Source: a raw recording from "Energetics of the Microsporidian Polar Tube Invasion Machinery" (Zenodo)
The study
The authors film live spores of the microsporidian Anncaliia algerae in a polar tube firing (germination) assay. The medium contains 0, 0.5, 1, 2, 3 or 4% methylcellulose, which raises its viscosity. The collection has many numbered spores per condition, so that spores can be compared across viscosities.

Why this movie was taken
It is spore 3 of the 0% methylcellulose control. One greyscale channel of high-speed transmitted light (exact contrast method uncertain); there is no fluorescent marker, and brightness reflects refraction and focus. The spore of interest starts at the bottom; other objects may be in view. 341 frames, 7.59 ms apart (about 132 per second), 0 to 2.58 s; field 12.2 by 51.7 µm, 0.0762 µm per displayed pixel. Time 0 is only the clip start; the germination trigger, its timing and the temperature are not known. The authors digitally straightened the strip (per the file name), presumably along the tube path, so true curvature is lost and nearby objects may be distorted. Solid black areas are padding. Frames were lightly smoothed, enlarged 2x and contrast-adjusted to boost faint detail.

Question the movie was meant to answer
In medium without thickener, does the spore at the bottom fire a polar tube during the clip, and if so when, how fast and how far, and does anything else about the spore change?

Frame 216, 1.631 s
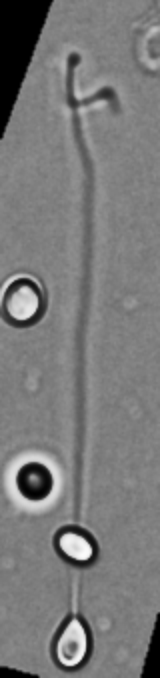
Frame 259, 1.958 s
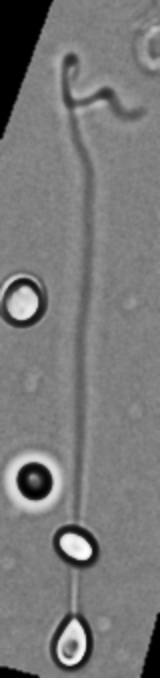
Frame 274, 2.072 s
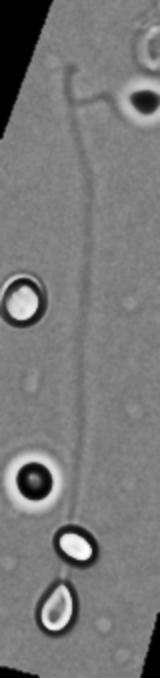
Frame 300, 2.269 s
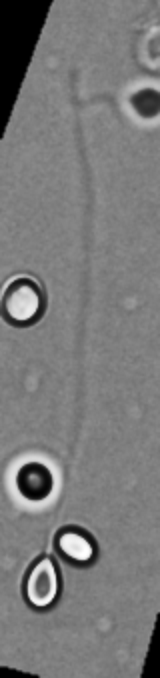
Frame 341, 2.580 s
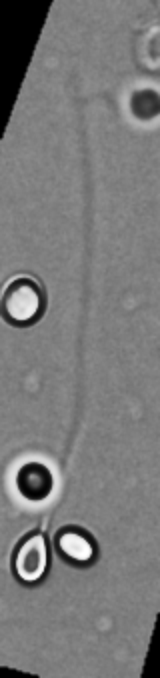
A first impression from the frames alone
The curled end straightens and its loop tightens as cargo leaves, suggesting that tube is drawn along its own path. Seen: at 1.988 s the arm zigzags through a dark knob and a hook; by 2.064 s it is an almost straight, shorter line to the droplet, and the knob is gone. The loop's turn then moves toward the spore by roughly 1.5 µm in total by about 2.5 s, while its crossing with the arm hardly moves, so the loop shrinks. Inference: if tube slides through the loop like a noose, both limbs supply length, which could account for perhaps 3 µm of the spore's roughly 7 µm travel without material shortening. A preformed rigid hook should not straighten so easily, and a pressure-straightened curl should recurl when pressure falls. Tension or a softened tube fits better.

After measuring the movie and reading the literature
Emptied tube tightens; its hooked arm stays put
In one film, as a microsporidian spore finishes squirting its contents through its long tube, a loop in the tube tightens and the empty spore moves about 7 µm along the tube, but the bent end does not straighten as first thought: it fades and is partly covered by the released droplet.

A microsporidian spore fires a tube and then pushes its cell contents through it. Here the tube's last stretch makes a loop, crosses the shaft, and runs out as an arm with a dark knob and a hook. The first reader thought that as the cargo left, this end straightened and the loop tightened like a noose.

What cannot be tested comes first. No marks on the tube and no depth are available, so shortening of the tube material is not shown. The substitute test went against a simple version of it: the bends in the mid-shaft stay in place within 0.2 µm, whereas uniform contraction toward a fixed far end should carry them about 2 µm tipward.

In this one event the loop's turn does retreat toward the spore, by about 1.2 µm, most of it within 0.14 s of release. Static objects move 0.3 pixel or less. The straightening is not confirmed: the visible arm keeps its course within 4 pixels, 8 at the bend, and its downturn persists. Droplet and halo cover the hook's outer end, and the tube loses over half its contrast, so the line looks straight. The covered tip itself cannot be measured.

The noose does not explain the spore's journey. Tube released from the loop toward the spore would leave more tube between spore and crossing, yet that path shortens from 38.4 to 32.9 µm in projection. Loop and spore both draw in toward a still mid-shaft. Tension fits, and so does some sliding along the tube's own path, but shortening, withdrawal into the spore, sliding into the hidden end and tilt are not separated.

Four opened movies show release, and in all four some bend or loop is pulled in; in two without release nothing similar happens. The support is uneven. Spore 14 loses 1% of shaft length, with its loop drawn in 0.44 µm and its hook in place. Spore 10 changes by about 0.2% and loses its curved limb, so the fixed hook is not general. The 4% spore shows a 2-3 pixel change in its last frames. Only the main film, one of four, shows the spore moving several micrometres.

The nearest paper opened reports shortening after discharge, 3% on average in this species and 24% in another; a review also states a J-shaped hook. The source text has no match for shortening or recoil. What is left is modest: loop tightening tied to release, and one spore towed about 7 µm, mechanism untested.

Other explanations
1. Tube sliding along its own path (first reader). Still bends in the mid-shaft are compatible with sliding, and loop tube may enter the shaft. But the visible arm is not drawn in, and sliding toward the spore has the wrong sign to explain spore travel without shortening. Sole cause of spore travel: about 5%.
2. Sliding the other way, through the crossing into the arm or the hidden end under the droplet: right sign; no visible lengthening of the arm, hidden end unmeasured. About 10%.
3. Withdrawal into the empty spore: fits an unchanged mid-shaft with loss near the spore. About 20%. E. hellem shortening was described as distributed, not retraction, a different species.
4. Projection. A flat 38.4 µm shaft would need about 31 degrees of tilt, about 20 µm of height, to look 32.9 µm long; the spore stays sharply outlined. Main cause about 15%; may contribute to the loop change.
5. Droplet and fading as cause of the apparent straightening: about 90%; supported by 1 event here, with the covered tip unmeasured.
6. Stage drift: excluded.
Items 2-4, material shortening (45%) and item 1 are shares of one question, where the length goes; about 5% is left for other causes.

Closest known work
PMC7526891 (opened): nearest. Same: A. algerae live firing, cargo expelled and still attached, tube shortens afterwards (24% E. hellem, 3% A. algerae, 5% E. intestinalis at 3 s); cites an earlier A. algerae report. Different: passages read do not describe a distal loop or spore displacement. Left as new: one event with loop tightening, still mid-shaft and several-µm spore travel, and the tightening seen in 4 of 4 opened releases.
PMC10931468 (opened): V. necatrix, tube shortens after cargo emergence; wall stretches around cargo, then contracts. No loop.
PMC10468886 (opened): review; J-shaped hook at the tip of A. algerae tubes, and rapid shortening once sporoplasm is released.
PMC10381864 (opened): review; PTP1 elasticity, tube flexibility.
PMC10942582 (opened): source; no match.
PMC10229552 (not opened; abstract): A. algerae tube proteins; PTP3 absent from the end-terminal part.

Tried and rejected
Straightening of the visible arm: rejected by ridge tracing. Drift: rejected. My earlier reading, contraction toward a fixed far end: weakened by the still mid-shaft bends. In the upper shaft (rows 148-288) the best shape shift is 7-16 rows toward the spore, but the top bend straightens there, so this is not a clean marker.
A minimal-path trace gave 40.5 µm before release but detoured round the neighbour spore; replaced by row-wise tracing. Spore segmentation merged with the neighbour after frame 300; edges used instead. The half-maximum loop edge is affected by fading, so the darkest point is preferred. Controls without release: spore 2 distal shift at most 0.05 px; 1% spore 3 at most 0.65 px, in a clip whose field moves.
Could processing make it? Averaging: no, single frames show arm, loop and spore changes. The contrast curve and fading did create the apparent straightening. Straightening of the strip looks fixed in time, since static objects do not move, but can distort absolute lengths. Projection remains open. The clip ends while the spore is still moving.

